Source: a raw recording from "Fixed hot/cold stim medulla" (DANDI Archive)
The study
The authors image calcium in the hindbrain of live larval zebrafish by two-photon microscopy while the water flowing past is warmed and cooled, to ask how neurons of the medulla represent hot and cold.

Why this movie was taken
It is one recording of many, not chosen for its content. Optical planes were recorded one after another, each during its own run of the same temperature sequence. This is plane index 9 of fish 85 (6 days post fertilisation, nac -/-; Elavl3-H2B:GCaMP6s), aimed at the medulla; neighbouring regions may be included. Grey shows nuclear GCaMP6s: each small spot is a nucleus, brighter when its neuron is active. One panel, 171 frames, each a 6.3 s average, 0-1068 s; 0.893 µm per pixel. Brief events are blurred by averaging and smoothing. Contrast is fixed; motion and bleaching are uncorrected, focus may drift, orientation may be rotated or mirrored. Approximate water temperature (°C): 24.6 at start; 18.3 at 77 s; 25.3 at 103 s; 30.8 at 159 s; 28.6 at 194 s; 33.9 by 214-225 s; 32.0 at 318 s; 17.8 from 413-497 s; 25 from 538-625 s; 32-33 from 654-742 s; 25.2 at 807 s; 23.9 at 869 s; 18 from 918-969 s; 29 from 1004-1018 s; 25.2 at 1050 s; 30.8 at end.

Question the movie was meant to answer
Does the brightness of nuclei in this plane change with water temperature, and if so, where and when?

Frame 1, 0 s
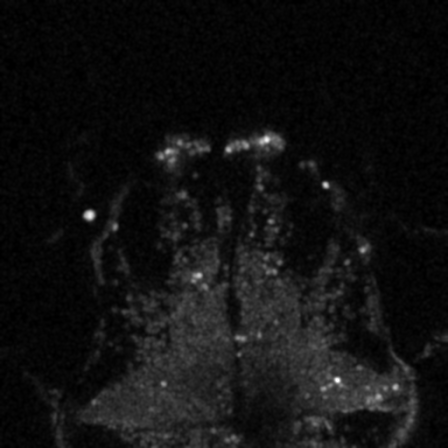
The hindbrain of a living 6-day-old zebrafish larva is resting in water at 24.6 °C, before the first cooling. Paired halves of neural tissue flank a dark midline, with densely packed nuclei in the broad part and looser columns toward the narrow end. This probably includes medulla plus neighbouring regions, but I can't assign the head end from one frame.

Nearly all neurons carry GCaMP6s fused to histone, so calcium entering during firing reaches the nucleus and brightens it, then fades over seconds. In other larval zebrafish work, trigeminal sensory neurons detect water temperature and pass it to the hindbrain, where some cells follow heating, others cooling, and some the rate of change; these signals help steer swimming. Here the water will cool and warm repeatedly, testing which nuclei follow it and whether they repeat.

At this baseline most nuclei are dim, consistent with low activity. Brighter ones form paired clusters at the narrow end, small groups beside the midline, and a scatter in one lateral wing. These could be tonically active neurons, but high expression would look the same, and the isolated spots outside the brain may not be neurons. Only change over time can separate them.

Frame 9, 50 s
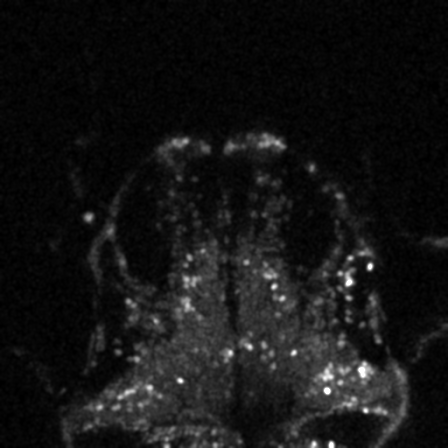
Scattered hindbrain neurons are becoming active as the water cools for the first time (24.6 °C until 27 s, about 22 °C now, 18.3 °C by 77 s). Small groups along both sides of the midline brighten gradually from about 19 s, before cooling begins, so their start isn't a cold response. From 38 s, at about 23 °C, much stronger nuclear GCaMP6s signals appear in the wings and a lateral column, then by 44 s in a few cells straddling the midline, and most persist or grow at 50 s. The surrounding nuclei stay dim, so this is selective recruitment rather than a brain-wide rise.

The tissue shifts through focus mainly before 25 s, so the fading of the wing's original bright nuclei and the early medial rise are both ambiguous. Afterward it slides nearly 2 µm along its length as the water cools, so movement isn't over, but individual cells brighten too strongly against steady neighbours for this to be movement alone. The staggered onset could reflect different cold thresholds or relay from thermosensory input, but swimming or arousal could also drive it. The response is bilateral but by 50 s stronger on one side, perhaps because the plane is tilted. Repeated cooling must test whether these are cold-responsive cells.

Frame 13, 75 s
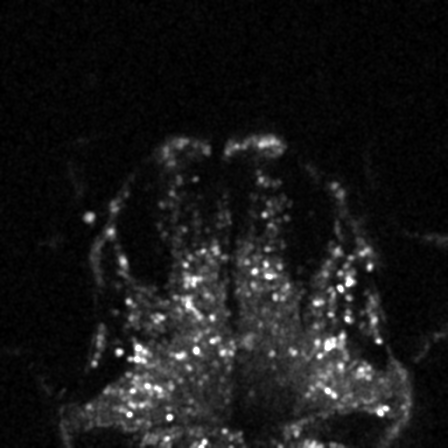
Cooling is recruiting a much larger hindbrain population, and this looks like a build-up rather than a single burst. Water is close to its coldest (18.3 °C at 77 s), and nuclei in the paired medial columns brighten over successive frames from about 57 s, followed by clusters beside the lateral wings from about 63 s. Most stay bright at 75 s. The wing that lagged at 50 s now has many active cells, so the earlier side bias was partly a difference in timing, not just plane tilt.

The responses differ between cells: one isolated nucleus fades soon after 50 s, and a group beside the midline fades by 75 s while its neighbours climb. Slowly growing cells probably follow cold level or accumulate input, whereas fading ones may adapt or signal the temperature change; slow nuclear calcium would prolong both. Some margins also change, and the spot outside the brain brightens by nearly a third from 50 to 75 s, so a shift in focus may contribute to both gains and losses. The recruited cells rise much more than that, from a third or half of their 75 s brightness at 50 s, and one after another, which favours real calcium entry. Arousal or swimming remains possible.

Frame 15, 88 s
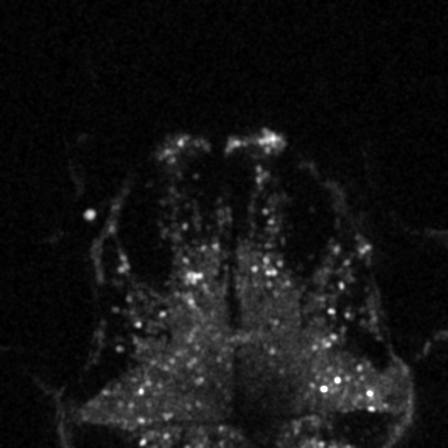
Much of the cold-period activity signal is dropping away as the water starts rewarming (18.3 °C at 77 s to 25.3 °C by 103 s), but the tissue is also moving through focus, so not all of this loss can be read as neurons falling silent. Bright nuclei in both wings and the lateral column thin out by 82 s and more by 88 s, while the paired clusters beside the midline dim less and keep their pattern. If calcium explains the contrast, the medial cells hold activity longer or have slower decay, and the lateral cells probably lose their cold drive sooner.

Three or four nuclei in one wing stand out at 88 s where none matched them at 82 s. They could be answering the onset of warming, or have moved into the plane: wing margins and tissue texture change together, and a band across the midline sharpens. The same drift means the earlier build-up may also be partly optical; the second cooling must decide.

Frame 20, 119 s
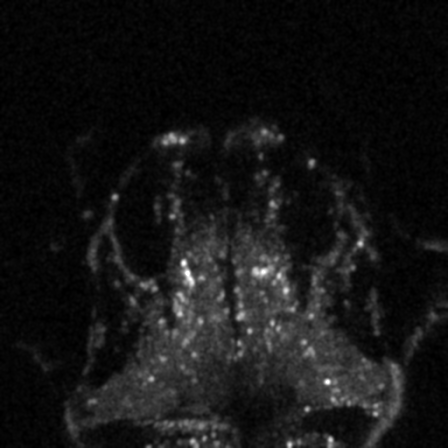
Rewarming first leaves the hindbrain quieter, then a bilateral medial population brightens abruptly at 119 s. From 88 to 113 s the lateral column keeps fading as the water reaches 25.3 °C (103 s), as expected if cold drive is being withdrawn. A small group in the previously quieter wing lights at 94-101 s and is mostly gone by 119 s, as are the nuclei that stood out in the other wing from 88 s, so both may signal the temperature change rather than warmth itself.

At 119 s, about 35 nuclei along both sides of the midline rise within one frame, joining paired groups that had stayed visible throughout. Heating doesn't explain this: warming ended at 103 s and the water is drifting down, at about 24.6 °C. A swim or arousal burst would be sudden and bilateral like this, and a delayed effect of the rewarming is possible, but swimming wasn't recorded.

Focus limits the detail: the bright spot outside the brain dims from 107 s, so it can no longer serve as a stable reference. Between 113 and 119 s the tissue moves by only about half a micrometre, though, so most of the newly bright nuclei probably fired rather than entering the plane.

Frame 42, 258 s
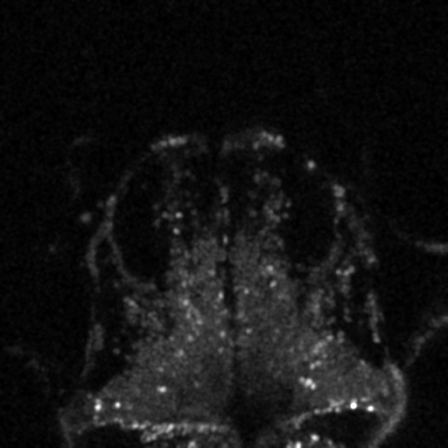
Heating now triggers brief bursts in a bilateral medial population. These nuclei are quiet at 157 s, flare at 163 s as the water reaches about 31 °C, and have lost most of the rise one frame later. They are quiet at 188 s as the water cools toward 28.6 °C, and flare again at 214 s at 33.3 °C, again mostly gone by 220 s. Of the 35 nuclei that flare first, 27 flare again, where about 4 would match by chance, suggesting a fixed heat-linked set. Tissue slides 3-4 µm with each heating, but at 157 s it has already moved almost as far while the cells are silent, so movement alone doesn't make the burst.

A third one-frame burst at 232 s breaks the simple rule. The water has levelled off near 33.7 °C, the nuclei are mostly different, and they are dim again by 239 s. So the medial tissue may be firing with swims or arousal that heating makes more likely, rather than reporting temperature itself. The 119 s burst shared almost no nuclei with the one at 163 s and was another separate event.

A small wing cluster builds from about 226 s and persists at 258 s, with the water still at 33 °C. Unlike the medial bursts, it may follow sustained warmth.

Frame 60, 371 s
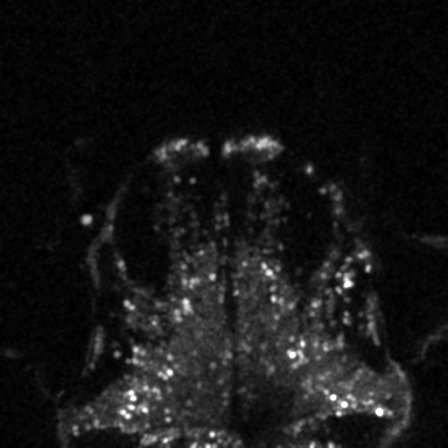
A second cooling is recruiting the hindbrain again, with both lateral wings and a lateral column joining by 371 s, much as in the first cold period. The water falls from 32 °C at 318 s to about 24 °C now, on its way to 17.8 °C by 413 s.

Before that, most nuclei are quiet in steady tissue, with one striking exception: at 283 s a bilateral medial burst lights dozens of nuclei for a single frame. The water is steady near 32.7 °C and the tissue hardly moves, so neither heating nor drift explains it. It reuses some of the 163 s nuclei, so a swim or arousal burst probably recruits part of the same medial network. A few wing nuclei stay bright throughout the warm period and fade only below about 26 °C, as sustained-warmth cells would.

One medial nucleus climbs from about 264 s, well before cooling, then strengthens after 318 s as others beside the midline join by 333 s. Lateral-column cells follow at 333-352 s, while the water is still about 30-27 °C, and most of them were also active in the first cooling. They seem to answer falling temperature rather than cold alone. The tissue slides about 3 µm over the same period and the spot outside the brain brightens, so the wing surge at 371 s may be partly optical.

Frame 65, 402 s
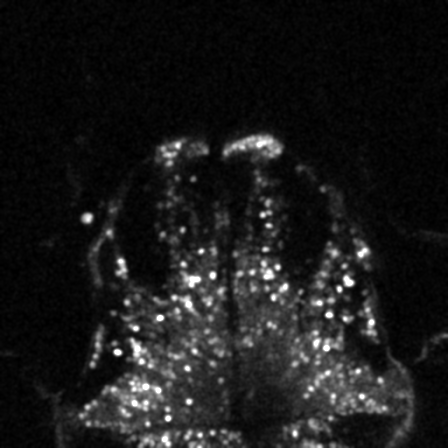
The second cooling is now recruiting a much broader hindbrain population, building over tens of seconds as the water nears its cold plateau (17.8 °C by 413 s). Medial nuclei already bright on both sides at 371 s hold their places and mostly strengthen, while neighbours join them. From about 390 s the looser column toward the narrow end on one side gains a string of active cells, and by 402 s the lateral column and both wings are densely dotted. This gradual addition resembles the first cooling, strengthening the case for cold-responsive cells. Different cold thresholds, network spread or accumulating nuclear calcium could each produce it.

Some of the gain is probably optical. The paired narrow-end clusters change texture, nuclei look crisper, wing borders shift, and several wing cells bright at 371 s fade or are replaced. The spot outside the brain brightens by about a third over the same time, which fits a change of focus. The medial cells that stay in place are the most secure evidence; the new wing cells are less so. Whether activity lasts through the steady cold will help separate cold-level coding from responses to cooling.

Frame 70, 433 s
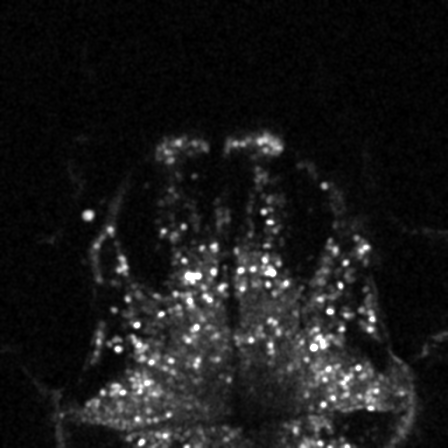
The medial neurons are holding their activity through the first 20 s of steady cold (17.8 °C from 413 s), so they aren't responding only to falling temperature. The same constellation stays bright on both sides of the midline from 402 to 433 s, and several cells nearest the midline are stronger by 415-421 s. Sustained firing driven by cold level would explain this, although slow nuclear calcium decay could carry some of it this far; the rest of the plateau will be a better test.

Other cells diverge. Recruitment broadens until about 415 s, then parts of the wing and lateral column thin out, and the string toward the narrow end loses some members while others persist. These may adapt or encode cooling rate. A small group farther along the midline emerges at 427-433 s, possibly late-recruited.

Depth drift makes the losses and late arrivals less secure: one narrow-end cluster turns from a smooth crescent to separate grains, and wing borders change. The medial persistence is the firmer result.

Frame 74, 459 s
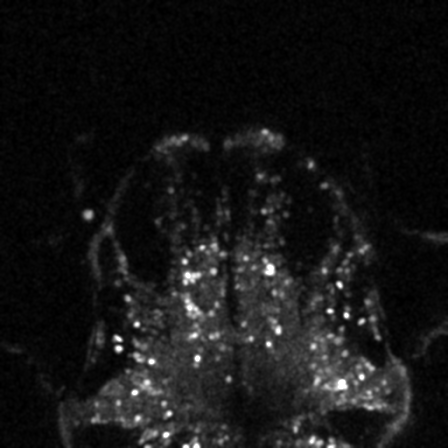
The cold-recruited population is splitting during constant cold (17.8 °C), with a medial core still active while many neighbours fade. One tight medial group on each side of the midline stays bright through 459 s, about 46 s into the plateau. Slow nuclear calcium decay alone is unlikely to last that long, so these cells probably keep firing with cold level. Other medial nuclei, especially a row beside the midline on one side, dim gradually from about 440 s, so the medial persistence I called firm at 433 s holds only for a subset. Since the water isn't rewarming, the faders may be adapting or may have signalled cooling itself.

Drift is a serious alternative. The narrow-end clusters blur, the spot outside the brain dims, and the wing borders change. Several lateral nuclei that become prominent at 446 s, and a ring of cells around a dim patch beside the midline by 459 s, may have moved into focus. A strong lateral-column nucleus dims sharply between 452 and 459 s, with the same ambiguity.

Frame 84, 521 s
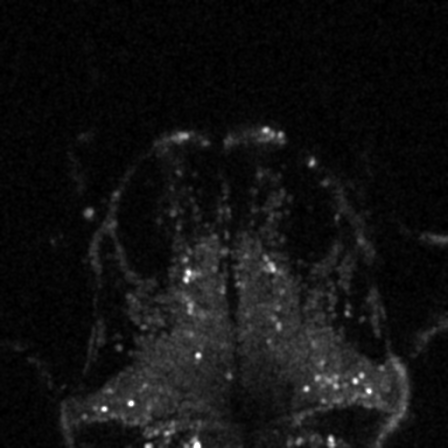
The medial cold core fires throughout the cold plateau and then loses its drive gradually as the water rewarms (17.8 °C until 497 s, 25 °C by 538 s). The tight groups on both sides of the midline, and the ring seen at 459 s, stay bright through 496 s, weaken from 503 s and are at roughly half strength by 521 s, with the water near 22 °C. Activity lasting over 80 s of constant cold, then falling in step with warming, fits cold-level coding better than cooling-rate coding. The spot outside the brain is steady from about 465 to 509 s, so the plateau activity is hard to blame on focus. The lateral columns, already much weaker by 459 s, dim a little further by 490 s in steady cold, as adapting cells would.

A sparse wing population does the opposite. A few nuclei in both wings, and one or two lateral cells, brighten at 503-515 s, then several weaken by 521 s. Nearly half of the wing nuclei sit where nuclei lit during the first rewarming (94-101 s), far more than chance matching would give, so these are probably warming-onset cells.

Tissue slides about 1 µm between 509 and 521 s, so movement may exaggerate the late medial fall.

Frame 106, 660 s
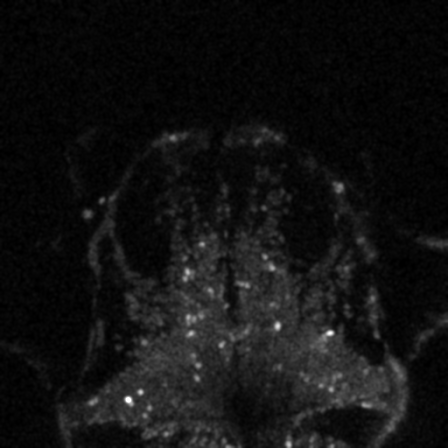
The hindbrain is mostly quiet through the 25 °C hold (538-625 s), but its medial population still bursts once before any heating. At 622 s dozens of nuclei on both sides of the midline flare for a single frame, with the water steady at 25.2 °C and the tissue still, and they are dim again by 628 s. A smaller bilateral flicker occurs at 572 s. Spontaneous swims or arousal could produce both.

Heating then recruits medial nuclei from 647 s, peaking at 653 s as the water reaches 32 °C, and most of that rise is gone by 660 s. About 20 of these 27 nuclei also flared at 214 s, so the heat-linked set has returned, again as a brief burst. These nuclei don't coincide with the cold core more than chance would predict, so hot and cold seem to use intermingled but largely different cells, unless the tissue's movement hides matches.

During the 25 °C hold, a small midline group is bright at 547-584 s. Its companions are gone by 591 s while one nucleus lasts beyond 616 s. It could be a delayed response to rewarming, but a spot at the brain's edge brightens over the same period, so a change of focus is as likely. A few wing nuclei shine strongly around 578-603 s, one to 616 s. Wing activity without a temperature change weakens my warming-onset label from 521 s.

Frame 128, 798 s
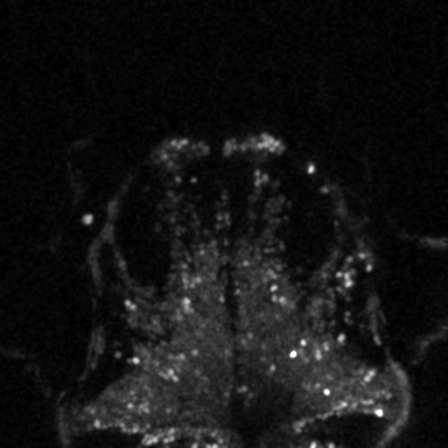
The medial heat burst leaves little behind while the water stays hot (32-33 °C, 654-742 s): the few nuclei still visible at 660 s are faint by 685 s, apart from some beside the midline. Sustained heat alone doesn't keep these cells firing, so they follow rising temperature, adapt quickly, or fire with a heat-triggered swim. The wings behave differently. A compact group in one wing brightens from about 691 s, persists through 779 s and is gone by 804 s, near 25.5 °C. At least two of its nuclei are the ones that stayed bright through the earlier warm period, so sustained-warmth cells are likely. Several nuclei in the other wing shine from 679 to 716 s and then fade.

Cooling recruits other cells. A medial trio and the lateral column become prominent from 754 s, and the column strengthens through 798 s, when several nuclei at the wing's base also appear. Its nuclei are those that answered the previous cooling while the water was still near 28 °C. The water now is around or above 25 °C, where much of this tissue was quiet after the cold, so these cells probably sense falling temperature or recent history rather than absolute cold alone.

Movement remains a rival: the tissue slides 3 µm and the spot outside the brain brightens as cooling proceeds.

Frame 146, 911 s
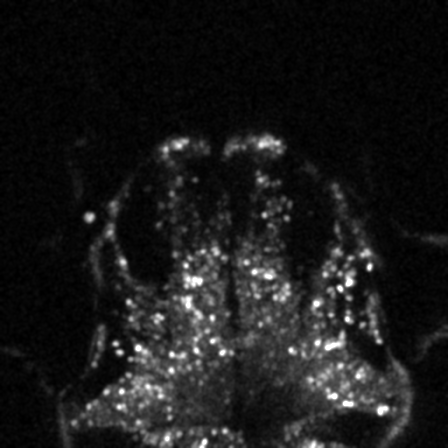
The third deep cooling is recruiting the broad cold-linked hindbrain population again, after a quiet pause that helps explain the earlier activity. As the water levels off near 25 °C (25.2 °C at 807 s, 23.9 °C at 869 s), the lateral column and wing-base cells lose most of their signal by 817-836 s and stay quiet at 854 s. The spot outside the brain stays bright and the column has dimmed by half before the tissue moves much, so this is probably real decay, supporting a response to falling temperature at 798 s. One wing nucleus flashes on and off during the pause, bright at 823-829 s, dark at 836-842 s and bright again by 848 s, so it fires intermittently and isn't simply a high expresser.

Recruitment restarts with the medial trio and a few midline and wing cells at 873 s, spreads strongly through the lateral column and wings by 892 s, then fills both medial columns by 911 s, near 19 °C. The lateral nuclei are the same ones that answered the last two coolings, though they started then from 32 °C and now from 24 °C. Differing thresholds or accumulating drive could stagger these groups. The third recurrence strengthens the cold link, but a spot at the brain's edge vanishes and wing borders shift after 873 s, so drift may add some cells.

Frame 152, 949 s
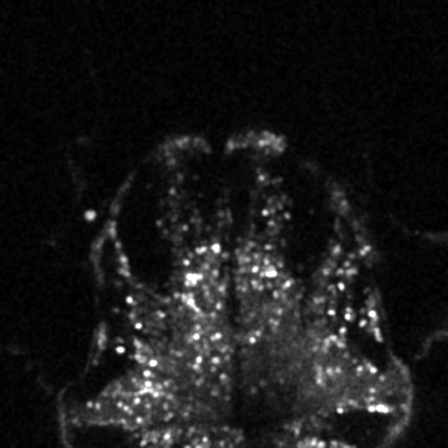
The cold-linked population is holding better in this steady cold (18 °C from 918 s) than it did in the second plateau. Most medial nuclei on both sides of the midline keep their places and nearly all their brightness through 949 s, about 30 s in, not just a tight core, which supports cold-level coding, though slow nuclear calcium may still contribute. Recruitment peaks around 917 s. The lateral columns lose about a third of their signal by 930 s and then hold to 949 s. The wings adapt most, above all on one side, where the cells bright at 917 s are at a quarter of their signal by 949 s. Because cooling has stopped, these wing cells are probably adapting or were driven by falling temperature.

A single nucleus beside the midline appears at 930 s and persists, while a few deeper medial cells opposite it stand out by 942-949 s, possibly late-recruited.

The spot outside the brain stays bright, arguing against general dimming, but the narrow-end clusters lose contrast and wing borders shift. Drift could therefore explain some wing losses and newcomers. The spot dimmed more in the second plateau, so part of the greater fading then may have been focus; the repeated medial persistence is firmer.

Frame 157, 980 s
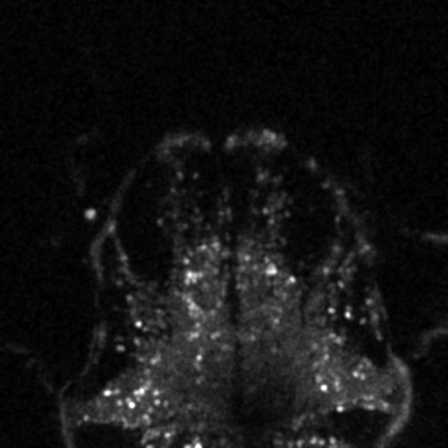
The medial cold population holds through the plateau and then loses drive as rewarming begins (18 °C until 969 s, about 19.4 °C now, 29 °C by 1004 s). Medial cells on both sides, including the tightest groups, keep most of their signal to 968 s, slip at 974 s and drop to about half by 980 s, again falling with rewarming and strengthening cold-level coding. Both lateral columns do much the same this time, losing only a little from 955 to 968 s before falling with the medial cells, so in this plateau they behave less like adapting cells than they did in the second.

The wings change differently. Their cold-period cells thin out through 974 s in steady cold, as adapting cells would, then a cluster in one wing and at least one nucleus in the other brighten at 980 s. Several of these are the very nuclei that lit during the first rewarming, and small wing groups have now lit at all three rewarmings from cold, largely restoring the warming-onset label I weakened at 660 s.

The ring around the dim patch beside the midline also returns by 961 s, about as late as in the previous plateau. That could be delayed recruitment or cold-linked drift to the same depth. The tissue moves less than 1 µm from 974 to 980 s and the spot outside the brain dims only slightly, so drift explains little of the fall.

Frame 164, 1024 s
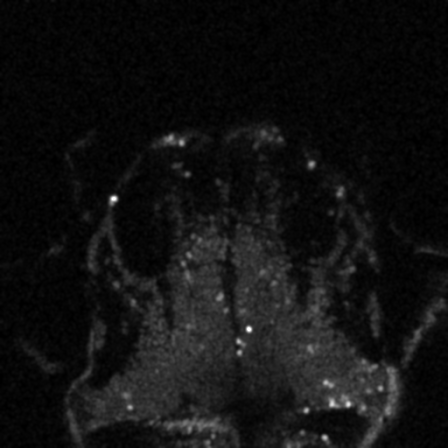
Rewarming is driving a sequence of hindbrain responses as the water goes from 18 °C at 969 s to 29 °C at 1004-1018 s. The wing clusters come first: several nuclei in one wing and fewer in the other are strong at 986-993 s while most cold-core cells fade, then dim by 999-1005 s. Half of the wing nuclei active in the first rewarming light again here, far above chance, so the warming-onset label now rests on the same cells.

Medial cells on both sides, especially one, burst at 999 s, with the water near 27 °C and rising fast. They are still partly bright at 1005 s and mostly dark by 1011 s, though the water is still about 29 °C. Many are nuclei that flared at 163 s, so rapid warming is a likely trigger, directly or through a swim. The tissue had already slid more than 4 µm by 993 s with these cells silent, so movement alone doesn't make the burst. One medial nucleus stays bright from 986 to 1018 s, outlasting its neighbours and hard to blame on drift.

A small midline group emerges at 1011-1018 s and strengthens by 1024 s, recalling the delayed group after the second cold period, with at least one nucleus the same. As then, the spot outside the brain fades while another at the brain's edge brightens in step with the group, so a change of depth may be what reveals it.

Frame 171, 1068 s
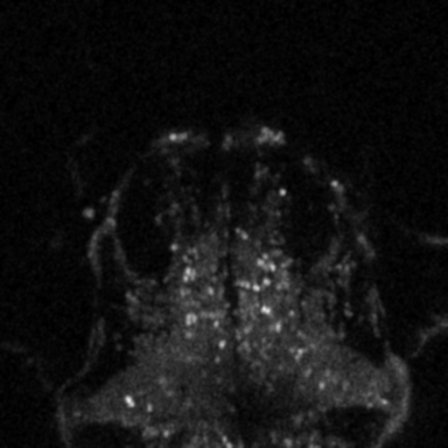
Reheating from 25.2 °C at 1050 s to 30.8 °C at the end sets off another medial burst on both sides. The nuclei are quiet at 1062 s but densely bright at 1068 s, and most are repeat members: 21 of the 35 nuclei that flared at 163 s, and over half of those at 214 s, flare again. This strengthens the link to rising temperature, though a heat-triggered swim could recruit the same cells, and the recording ends before duration can be judged.

Before that, as water cools from 29 °C, activity in one wing broadens through 1043 s and then weakens by 1055 s. Warming onset can't explain this phase; delayed responses to warmth or responses to mild cooling are possible. One midline nucleus stays strong until 1055 s while its companions fade sooner. It falls together with the spot at the brain's edge as the spot outside the brain returns, so its end, and perhaps its whole appearance, may reflect depth rather than firing.

The cold core fills this medial region too, but few of its nuclei take part in this burst, so heat and cold seem to use mostly different cells here. The tissue moves about 3 µm between 1062 and 1068 s, so that separation is not certain.

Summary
Skin temperature probably reaches these hindbrain neurons through trigeminal and other sensory relays, known from other work; this movie shows only their nuclear calcium. Each deep cooling recruited a broad bilateral population over tens of seconds (about 38-75, 333-415 and 873-917 s), spanning medial columns, lateral columns and wings. In the long cold plateaus the wings faded most. In the second plateau the lateral columns and many medial cells faded too, leaving a medial core; in the shorter third plateau most medial and lateral cells held. The survivors dimmed as rewarming began, over about 30 s from 503 s and faster from 974 to 986 s. Small wing groups, partly the same nuclei, brightened at each rewarming (88-107, 503-515 and 980-993 s), and another wing group stayed on through sustained warmth.

Medial nuclei on both sides also fired in brief bursts, mostly one frame long. Those during or just after fast heating (163, 214, 653, 999 and 1068 s) reused many of the same cells. Others came without heating (119, 232, 283 and 622 s), with different or only partly shared cells.

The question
Yes for cooling, and in part for heating. Cooling is the most secure: 415 and 917 s show dense recruitment in medial columns, lateral columns and wings, against sparse activity at 0 s. Medial persistence through the second and third plateaus suggests cold-level coding, while wing fading suggests adaptation or cooling-rate coding. Heating evokes medial bursts at its fastest phases, and two other planes of this fish, recorded in separate runs, burst at nearly the same points of the heating sequence. The bursts at steady 25 and 33 °C show that temperature isn't their only trigger.

The tissue slid by up to about 4.5 µm in step with heating or cooling rate, lagging by about 12 s, and depth changed too, so apparent rate responses are the least certain. Single nuclei were matched by position only and swimming was not recorded, so cell-by-cell tuning remains unproven.

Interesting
1. The same lateral-column nuclei answered cooling from about 32 °C (active by 346 and 798 s, with water still at 28-26 °C) and from 24 °C (by 892 s), yet were silent at a steady 24-25 °C. They may sense falling temperature relative to recent history. Moderately sure, because tissue movement also follows cooling rate; test with equal cooling steps from different starting temperatures, using volumetric imaging to correct depth.

2. Heat bursts and the cold core occupy the same medial territory but mostly different nuclei. The bursts could be swim commands: some medullary reticulospinal cells fire during forward swimming (PMC10545542), and larvae turn more and travel farther per bout in warmer water (PMC8456632). Bursts without heating favour this. Record tail or fictive swimming, then ask whether heating without a swim still recruits them.

3. A small midline group lit after all three rewarmings (about 119-138, 547-616 and 1011-1055 s), at least one nucleus being the same. It could be rebound after lost inhibition, or slow integration of warming, but it rose and fell largely with a spot at the brain's edge, so a recurring depth shift is at least as likely. Low confidence; repeat with depth tracking before varying cold duration.

